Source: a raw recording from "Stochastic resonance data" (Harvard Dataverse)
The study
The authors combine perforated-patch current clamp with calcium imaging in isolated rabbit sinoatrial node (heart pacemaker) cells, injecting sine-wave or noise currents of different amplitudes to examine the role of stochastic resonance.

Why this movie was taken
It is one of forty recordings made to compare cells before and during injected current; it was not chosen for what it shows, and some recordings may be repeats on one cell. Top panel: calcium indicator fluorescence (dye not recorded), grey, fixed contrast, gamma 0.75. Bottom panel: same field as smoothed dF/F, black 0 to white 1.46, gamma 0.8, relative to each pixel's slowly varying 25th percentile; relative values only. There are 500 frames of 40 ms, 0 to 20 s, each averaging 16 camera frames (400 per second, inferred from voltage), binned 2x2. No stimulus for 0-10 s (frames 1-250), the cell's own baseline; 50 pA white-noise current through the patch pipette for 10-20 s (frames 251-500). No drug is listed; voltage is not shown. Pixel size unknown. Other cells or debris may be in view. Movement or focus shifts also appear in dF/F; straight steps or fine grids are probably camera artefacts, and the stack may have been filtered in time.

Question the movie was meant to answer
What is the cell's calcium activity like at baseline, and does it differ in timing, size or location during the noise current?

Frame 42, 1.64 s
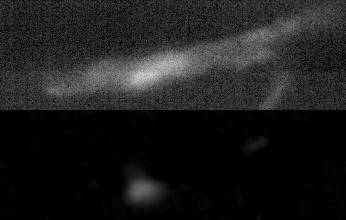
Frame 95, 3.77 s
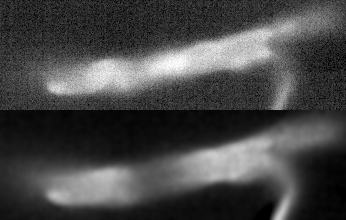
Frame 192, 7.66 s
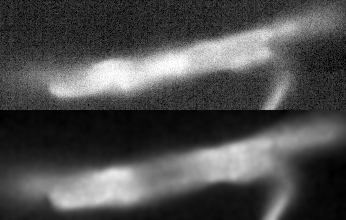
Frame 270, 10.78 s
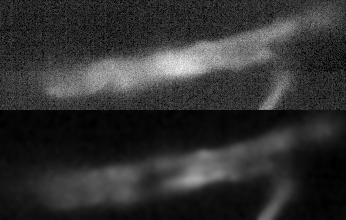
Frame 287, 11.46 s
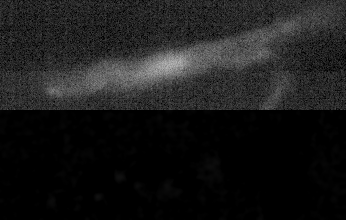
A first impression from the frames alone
One local release repeats almost the same shape 15 s apart, before and during noise. Seen: the releases at 1.64 s and 17.11 s occupy nearly the same spot and share an outline, a compact base with a faint extension across the cell. Releases at 12.26, 14.83, 16.55 and 19.00 s cluster close by, slightly nearer the tapered end. Known: ryanodine-receptor clusters have fixed positions. Inference: apparently random initiation may be a choice among a few fixed, reusable clusters, with noise changing when they fire more than where. The notes describe site variability but not this recurrence of shape.

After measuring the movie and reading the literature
Pacemaker calcium releases reuse a few fixed spots
In one beating rabbit heart pacemaker cell, small calcium releases between beats start again and again at the same few spots, with or without injected electrical noise, which pacemaker labs already describe as preferred release sites.

What could not be tested comes first: there is no receptor stain, voltage or drug, so why these spots fire is inference, and the full analysis rests on one cell.

Between beats, a sinoatrial node cell releases small packets of calcium from its store, and these help trigger the next beat. The first reader saw two such releases, 15 s apart and on either side of the start of injected noise, that looked nearly identical. They do: the rise maps of frames 42 and 428 correlate at 0.97 and their centres lie about 1 px apart, while the rest of the cell is still quiet. A shift of up to 1 px gives at most 0.18 dF/F there, against about 0.7 measured.

The pair is not special. Six of 55 strong origins, three before and three during noise, start at this spot, and 41 of 55 have a partner from another cycle within 5 px. Pairs from different cycles number 68 against 23-30 expected, and baseline-to-noise pairs 40 against 12-16 (p=0.001-0.002). This holds with only releases at least 160-200 ms before the beat peak and with this site left out (31 against 9). One cell-wide detectability null was only partly beaten; a local version was beaten clearly.

The shape claim is weak. Recentred, same-site footprints agree at median 0.89, but distant ones reach 0.71 and two of similar size up to 0.86; the pair diverges to no agreement within 120 ms. Widefield blur and 40 ms averaging can merge several sources into one spot, though they cannot bring separate cycles back to the same place.

Noise made beats more irregular (interval SD 0.031 to 0.094 s, p=0.002), but this site fired in 5/15 baseline and 5/16 noise cycles with overlapping lead times. So persistence of place is shown; a change in when sites fire is not. My test for a difference in the whole map was too weak to count, missing even a 30-40 px shift.

Among three usable other movies, 616 shows reuse clearly; 597 and 601 only at the lower threshold.

Preferred release locations are known. PMC5612473 tells users to place scan lines on them, PMC5500000 has a hot-spot display, and PMC13178966 models receptor superclusters as early-firing hotspots. In the parts of the source paper I read, recurrence of place is not discussed. What is left is a count, in one cell, showing that such spots persist through injected noise.

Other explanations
1. Chance or cell geometry: rejected for place (uniform and jitter nulls; detectability-weighted local jitter). Against my reading: a cell-wide detectability-weighted null was only partly beaten (p=0.008 for 5 px pairs, 0.19 for 8 px; at the lower threshold p=0.10 and 0.82, cross pairs p=0.018). It crowds points into the dim tips, where real origins are scarce, so I judge it a poor model. 5%.
2. Outline is generic, set by blur, smoothing, cell edge and the oval: largely true. Recentred, 42/428 correlate at 0.94 and same-site pairs at median 0.89, but distant events reach median 0.71 (95th percentile 0.92) and two size-matched distant events 0.83-0.86 (five others 0.48-0.67). 60% that this explains most of the outline.
3. Movement or focus: rejected by size. 2%.
4. Uneven start of the action-potential transient: rejected for frames 42, 119, 205, 338 and 428 (120-240 ms before the peak, flat cell signal); possible for frame 306 (80 ms). 5%.
5. Projection, averaging, excerpting: each frame averages 16 camera frames and 2x2 pixels in a widefield projection, and the stack may be filtered in time. This can merge neighbouring or stacked sources into one similar-looking spot and hide the true start, so 'one cluster' cannot be claimed. It cannot create return to the same 2 px in separate cycles. The two frames were picked by eye, but the statistics use all 500 frames.
6. Fixed calcium-entry, exchanger or glutamate-linked sites instead of receptor clusters: untested. 20-30%.

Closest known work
Nearest: PMC5612473 (opened, passages read), guinea-pig SAN cells: not every place under the membrane generates LCRs, and scan lines must be set on 'specific locations of LCR preferable activity over several cycles'. Same phenomenon; different species, no noise current, no recurrence statistic in the passages read.
PMC5500000 (opened, passages read): rabbit and guinea-pig SAN cells; the software shows 'Hot spots, i.e. locations of predominant LCR occurrences'. Same phenomenon; no before/during noise test in the passages read.
PMC13178966 (opened, passages read): rabbit SAN cells, dSTORM plus model; receptor superclusters act as hotspots that fire early in diastole and recruit neighbours. The mechanism, shown in a model.
PMC11592670 (opened, passages read): receptor cluster network, larger clusters as hubs.
PMC10205181 (opened, passages read): rat ventricular cells; recurring spark sites over 15 s mapped against RyR2, often lying between large clusters, which warns against equating a hot spot with one cluster.
PMC3695077 and PMC9437105: opened, no site recurrence in the passages read. PMC9665107 not available.
Left as new: only a recurrence count across the start of injected noise, in one cell.

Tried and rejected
Energy-distance comparison of site maps between phases (p=0.39): dropped as evidence of 'unchanged map', because it misses even a 30-40 px shift. Cell-wide detectability null: replaced by a local one. Frames 43 and 429 as a repeated spread: r=0.62, rejected. 588 recurrence: mask on a bright round object. 586: whole-cell events and centroids on the axis. The first reader's grouping of 12.26, 14.83, 16.55 and 19.00 s as one neighbourhood: at least three sites.

